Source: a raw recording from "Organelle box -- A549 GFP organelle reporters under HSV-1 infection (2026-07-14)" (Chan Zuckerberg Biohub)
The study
Live A549 human lung adenocarcinoma cells, each well carrying one GFP-tagged organelle marker (six markers in all), are left uninfected or infected with mCherry-tagged herpes simplex virus 1 (HSV-1) at MOI 3 and imaged on a spinning-disk confocal every 3 h.

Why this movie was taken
It is one field from infected well C4, in a collection made to follow organelle reporters with and without infection. This marker has 32 infected fields (wells C4, D4) and 18 uninfected control fields (A4, B4). It was not chosen for what it shows and may be uneventful. Top left: GFP-tagged MAP1LC3B, a marker for autophagosomes (maximum projection, which may not span the full cell depth). Top right: label-free phase, one plane. Bottom left: the virus's mCherry, which fills infected cells, one plane. Bottom right: Hoechst (DNA), one plane. Six frames, at 0, 3, 6, 9, 12 and 15 h after virus was added; 0.351 µm per pixel. Fluorescence is reduced in size and shown at gamma 0.7 with fixed contrast; the brightest parts can saturate. Bleaching, drift and focus are uncorrected. Cells can move, divide or detach unseen between frames.

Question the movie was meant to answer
Do the MAP1LC3B signal, cell shape, viral mCherry and DNA stain change over 15 h after virus addition, and if so when and in which cells?

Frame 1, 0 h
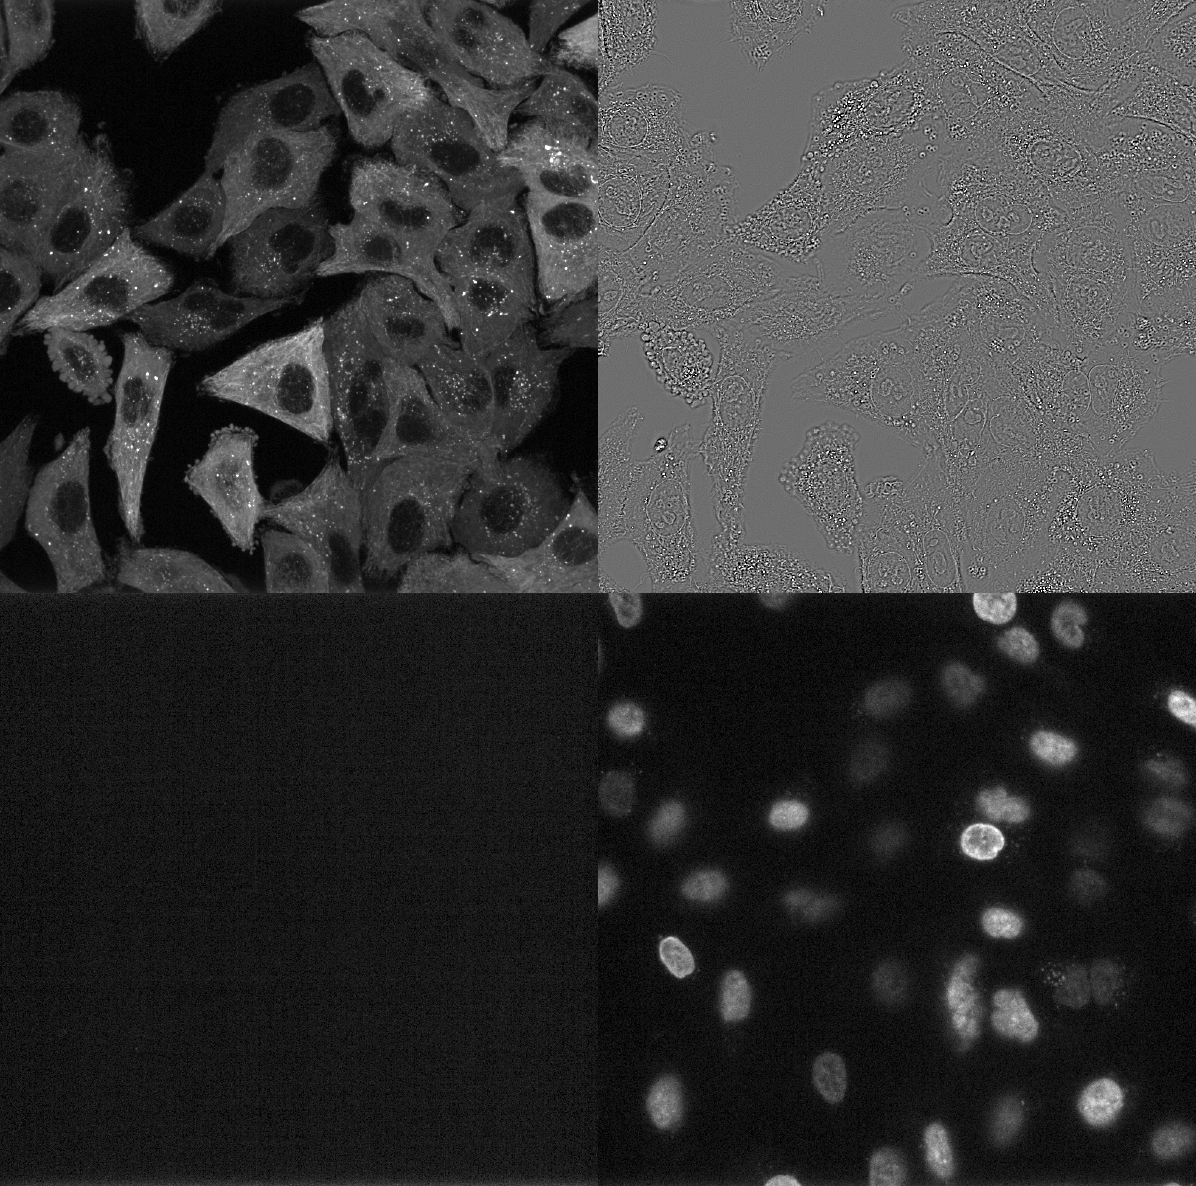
These A549 lung epithelial cells are running basal autophagy, with no viral expression detectable yet. LC3B is made as a soluble cytosolic protein; when a cell builds an autophagosome, it attaches LC3B to lipid on the growing membrane, which later fuses with a lysosome. Both pools are probably visible here: a diffuse cytoplasmic haze and bright puncta, which vary widely in number between neighbours. Puncta alone cannot separate faster formation from slower clearance, and some may be aggregates. LC3B is largely excluded from nuclei, and in several cells, clearest in the triangular one, it has a fibrous texture that fits its known binding to microtubules.

In other work, HSV-1 capsids travel along microtubules to the nucleus, where the viral genome is transcribed and replicated. Viral ICP34.5 can bind Beclin 1 and restrain autophagy, but strongly depending on cell type: it blocks autophagosome formation in neurons and fibroblasts, yet has no effect in corneal epithelial cells (PMC9655901). The experiment asks whether the LC3B pools shift as infection proceeds. The mCherry is at background, as expected before viral genes are expressed.

Most cells are spread and adherent, with intact oval or lobed nuclei. Two cells already have blebbed margins, one around a small, compact, bright-rimmed nucleus. They were probably stressed beforehand, so later blebbing cannot automatically be blamed on the virus. Hoechst brightness partly reflects focus in this single plane.

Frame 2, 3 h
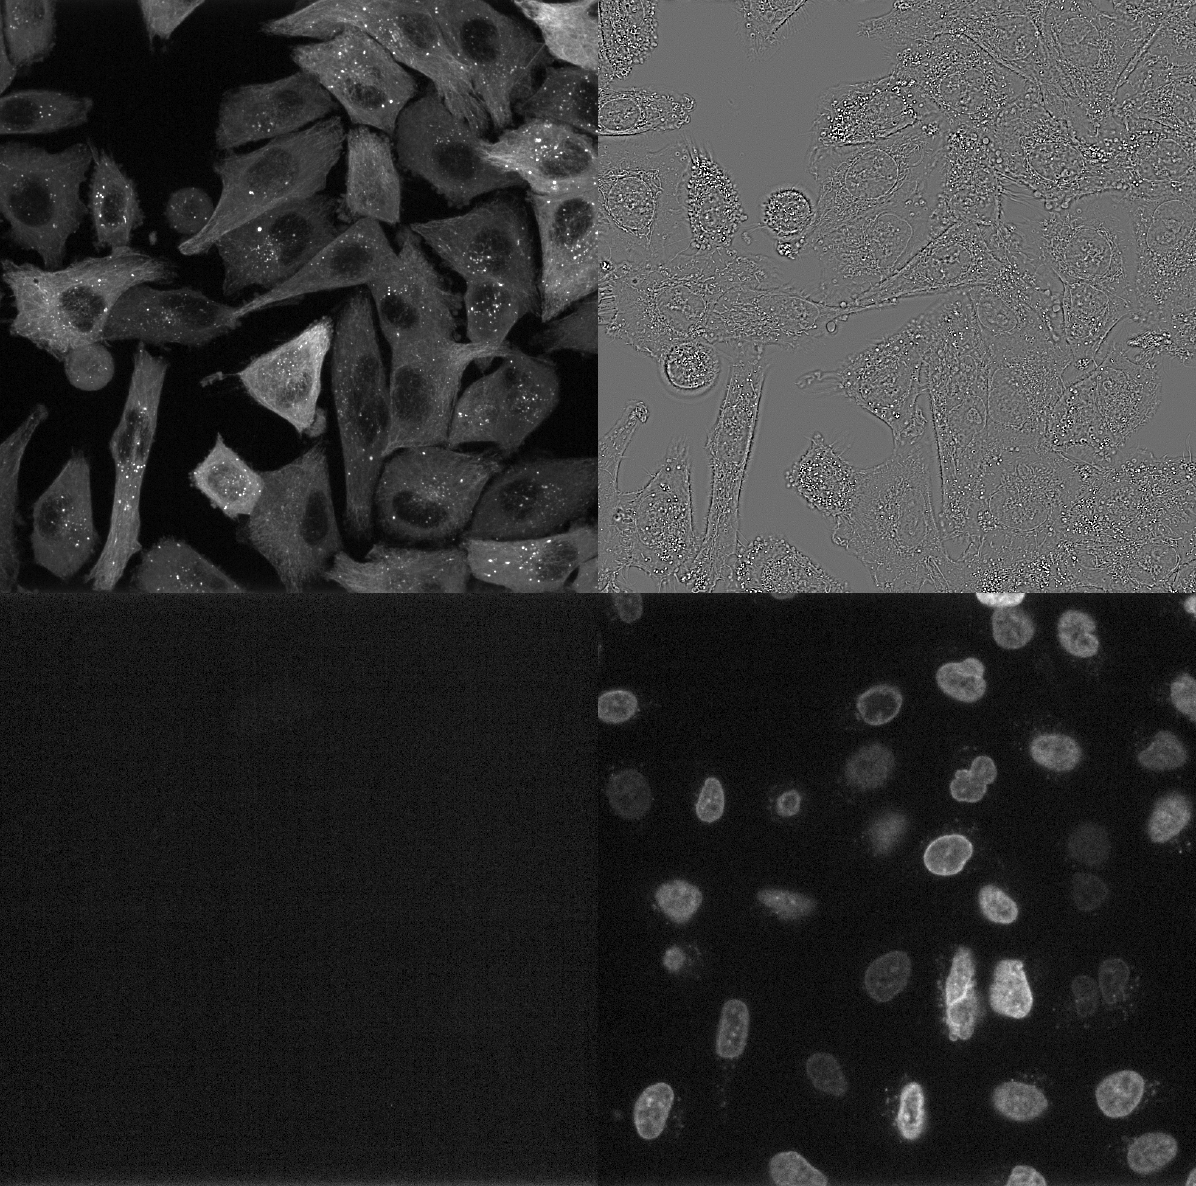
One cell is probably entering productive infection. In the upper-middle cell beside the open gap, mCherry rises barely above background, and the same cell's Hoechst now forms a rim around a dark interior. In other HSV-1 infections, growing viral replication compartments push host chromatin to the nuclear edge, which would fit. Sharper focus accentuates nuclear rims generally, but few other nuclei look so hollow. Elsewhere mCherry stays at background, which cannot exclude viral entry or early gene expression.

Two cells have rounded up: the blebbed one with the compact nucleus and, probably, the granular cell above it. Both have small nuclei, no mitotic chromosome figures and no mCherry, so stress or death seems likelier than division, with the virus's role unclear. The other blebbed cell and the triangular cell have contracted.

LC3B puncta remain uneven, with larger perinuclear clusters in some cells but no consistent population-wide shift. The early mCherry-positive cell shows no distinctive LC3B pattern.

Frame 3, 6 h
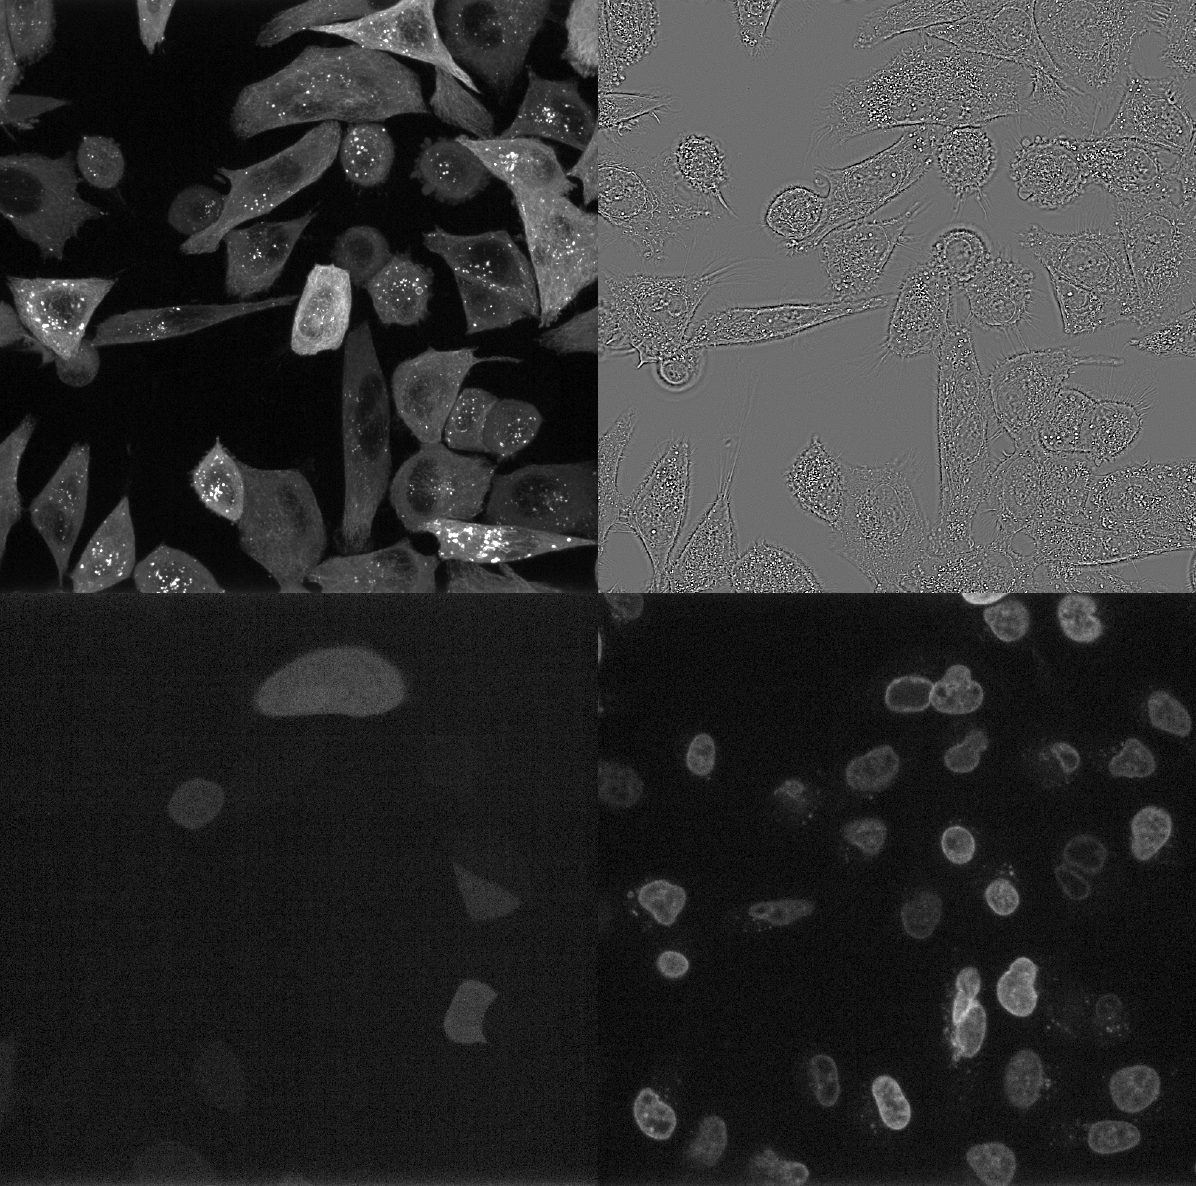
Several cells have now entered detectable viral expression, and the cell layer is coming apart. mCherry is strongest in the large upper-middle cell, supporting the earlier call of infection there. The signal spans its hollow nucleus and an adjacent lobed nucleus that apparently belonged to the LC3B-brighter neighbour, and both mCherry and LC3B haze are even across the pair, so the two cells have probably fused, though overlap is possible. The granular cell that rounded up by 3 h is also positive, so its rounding may have been an early effect of infection. The rounded cell with the compact nucleus stays at background, so its earlier blebbing and rounding still fit stress at least as well; the other blebbed cell is faintly positive.

Many cells have contracted or rounded, opening gaps and leaving thin retraction fibres, probably as adhesions and cytoskeleton are remodelled; cells cover about 53% of the field, down from 68% at 3 h. Many of these lack mCherry. Uninfected wells instead spread and close their gaps over the same hours, so ordinary culture stress is an unlikely cause; infection below detection or signals from neighbours could contribute.

LC3B puncta are larger and brighter in many cells, including a few ring-like structures suggesting swollen vesicles. Their summed signal nearly doubles within this interval, while it falls in uninfected fields. The rise occurs with and without mCherry, so it begins before the reporter is visible in many cells; whether formation rises or clearance stalls remains unresolved.

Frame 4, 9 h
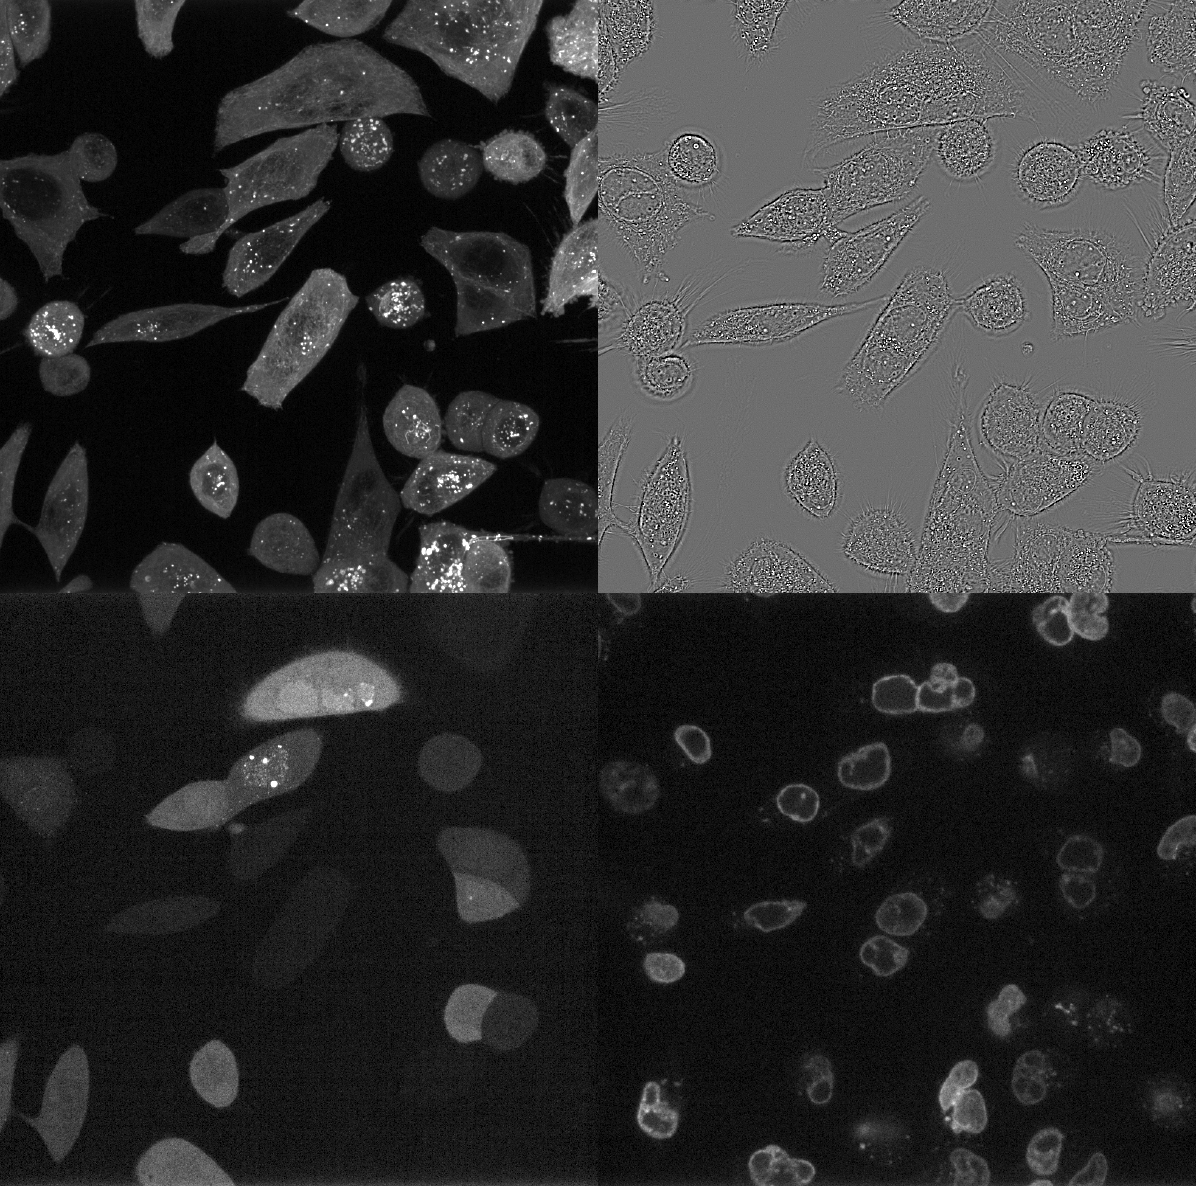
Productive infection is spreading through the layer and intensifying. The upper-middle cell's mCherry has risen sharply and now concentrates in its nuclei; that cell and a newly positive one below also show bright foci over hollow nuclei, possibly viral protein accumulating at replication or assembly sites. In the upper-middle cell the foci lie over the lobed nucleus, not the one that turned hollow first. Hollow, rim-stained nuclei are now widespread, roughly four in ten against about one in eight at 6 h, including in faintly positive cells. Uninfected nuclei stay filled, so this fits host chromatin being displaced before reporter expression peaks.

LC3B is diverging between cells. Averaged over all cells, puncta signal per cell area is about three times its 0 h level, partly concentrated by contraction, and it is highest in mCherry-negative cells, several of which carry dense, large clusters. In mCherry-positive cells it is less than half as high, and the upper-middle cell has lost more than half of its puncta as mCherry rose. Viral restraint of autophagosome formation could explain that drop, as could faster clearance or a general loss of LC3B, whose haze also dims there. Some positive cells keep puncta.

The compact LC3B-bright cell is now longer, dimmer and binucleate, with faint mCherry, and its dim rounded neighbour has gone, so the two probably fused. The rounded positive cell has re-spread, so its earlier rounding was not terminal.

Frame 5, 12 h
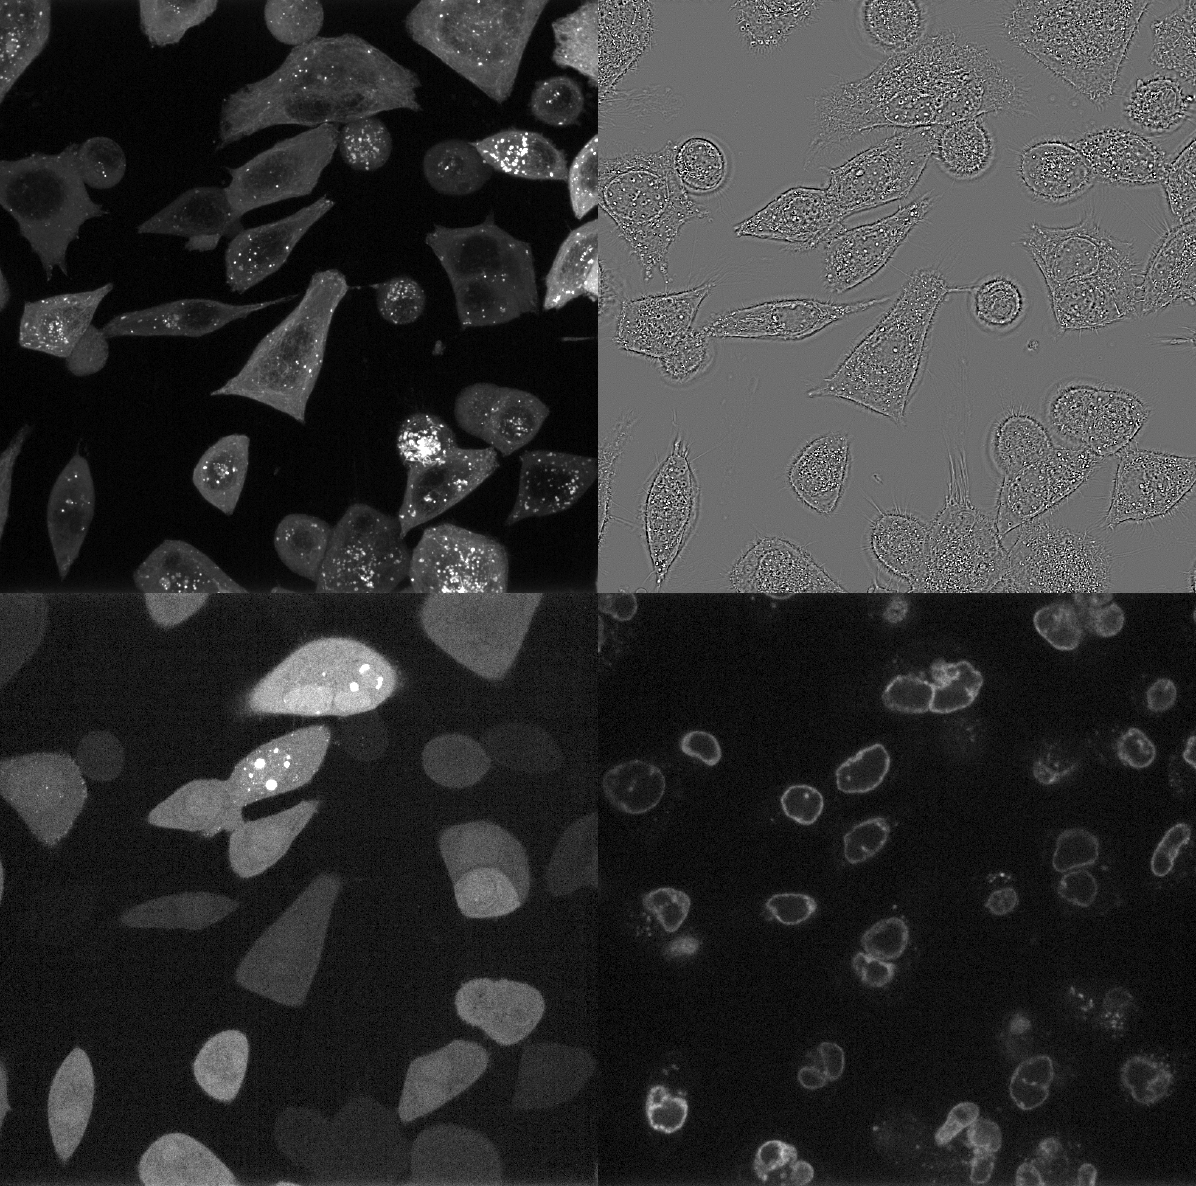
Viral expression has become the majority state: mCherry is detectable over about 24 of 29 nuclei, against 14 of 32 at 9 h. The large cell beside the upper-middle cell and the cluster-rich lower cell have switched on mCherry clearly, and faint cells have brightened, including the narrow lower neighbour and the compact binucleate cell. In the two foci-bearing cells, many fine nuclear foci have given way to fewer, larger round ones, consistent with growth and merging of viral protein accumulations.

Two touching lower-right cells, previously divided by a sharp mCherry step, now match in brightness. The dimmer cell has risen to its neighbour's level while the brighter one has not been diluted, and an LC3B boundary still runs between them, so separate synthesis explains this better than fusion. Another pair nearby keeps its mCherry step, so contact alone does not cause mixing.

LC3B puncta decline as cells switch on: the large cell has lost roughly 70% of its puncta signal, the narrow cell nearly half, and the cluster-rich cell about a quarter. This supports reduced autophagosome formation or faster clearance as viral expression rises. Their earlier puncta may therefore reflect infection before visible mCherry, rather than stress alone. An mCherry-negative rounded cell is still packed with puncta, partly concentrated by its rounding. Other rounded cells have re-spread.

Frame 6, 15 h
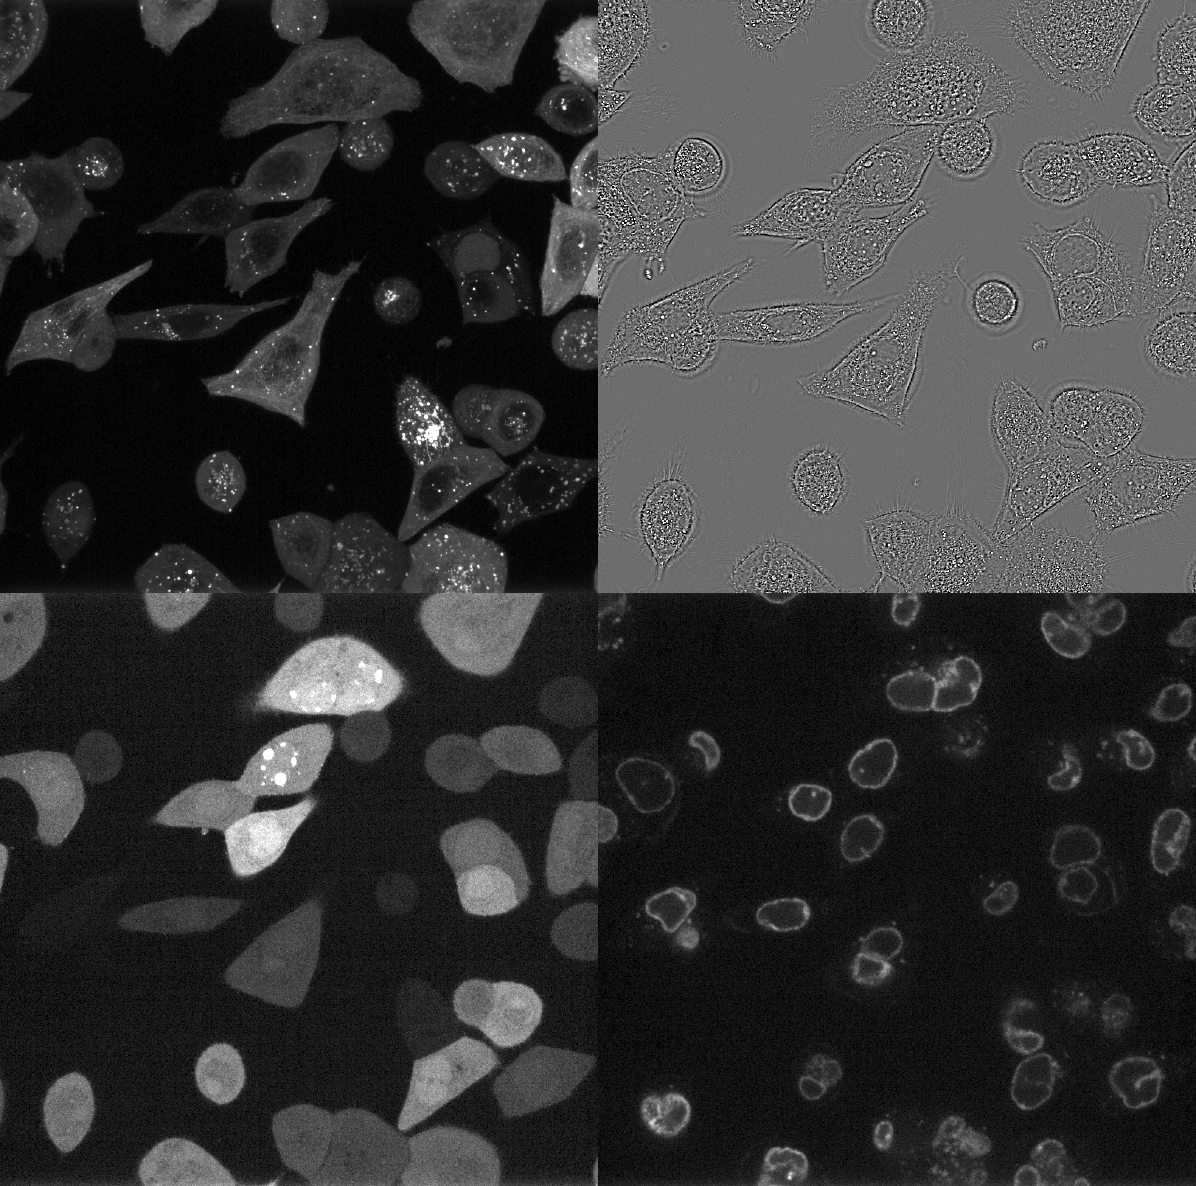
Viral expression is still climbing at 15 h, but cells are at different stages. The lower cell of the central trio brightens sharply, with mCherry concentrated in its nucleus but no large foci. In the upper-middle cell, clear foci now lie at the edge of the nucleus that turned hollow first, so nuclei that probably share a cytoplasm can still progress separately. Late responders, including the cluster-rich upper-right cell and a right-edge cell, are now clearly positive. The matched lower-right pair shows a sharp mCherry step again, with the once dimmer cell now the brighter, so these cells are probably separate and accumulate viral protein at different rates.

In the right-hand touching pair, the upper cell's LC3B has reversed its distribution. Its nucleus, dark at 12 h, is now about four times brighter and its cytosolic haze less than half as bright, while puncta remain in the cytoplasm. Soluble LC3B has probably entered or been trapped in the nucleus as the cytosolic pool shrank. The cell still holds its mCherry, which argues against a burst plasma membrane.

Both late responders, and the brightened trio cell, have fewer or dimmer LC3B puncta, again fitting viral restraint of autophagosome formation, though faster clearance or bleaching could contribute. The densely punctate rounded cell has re-spread, keeps its clusters and is barely mCherry-positive. However, two strongly positive, rounding lower-left cells keep their puncta, so loss is not universal. Most cells remain attached, with no obvious mass lysis.

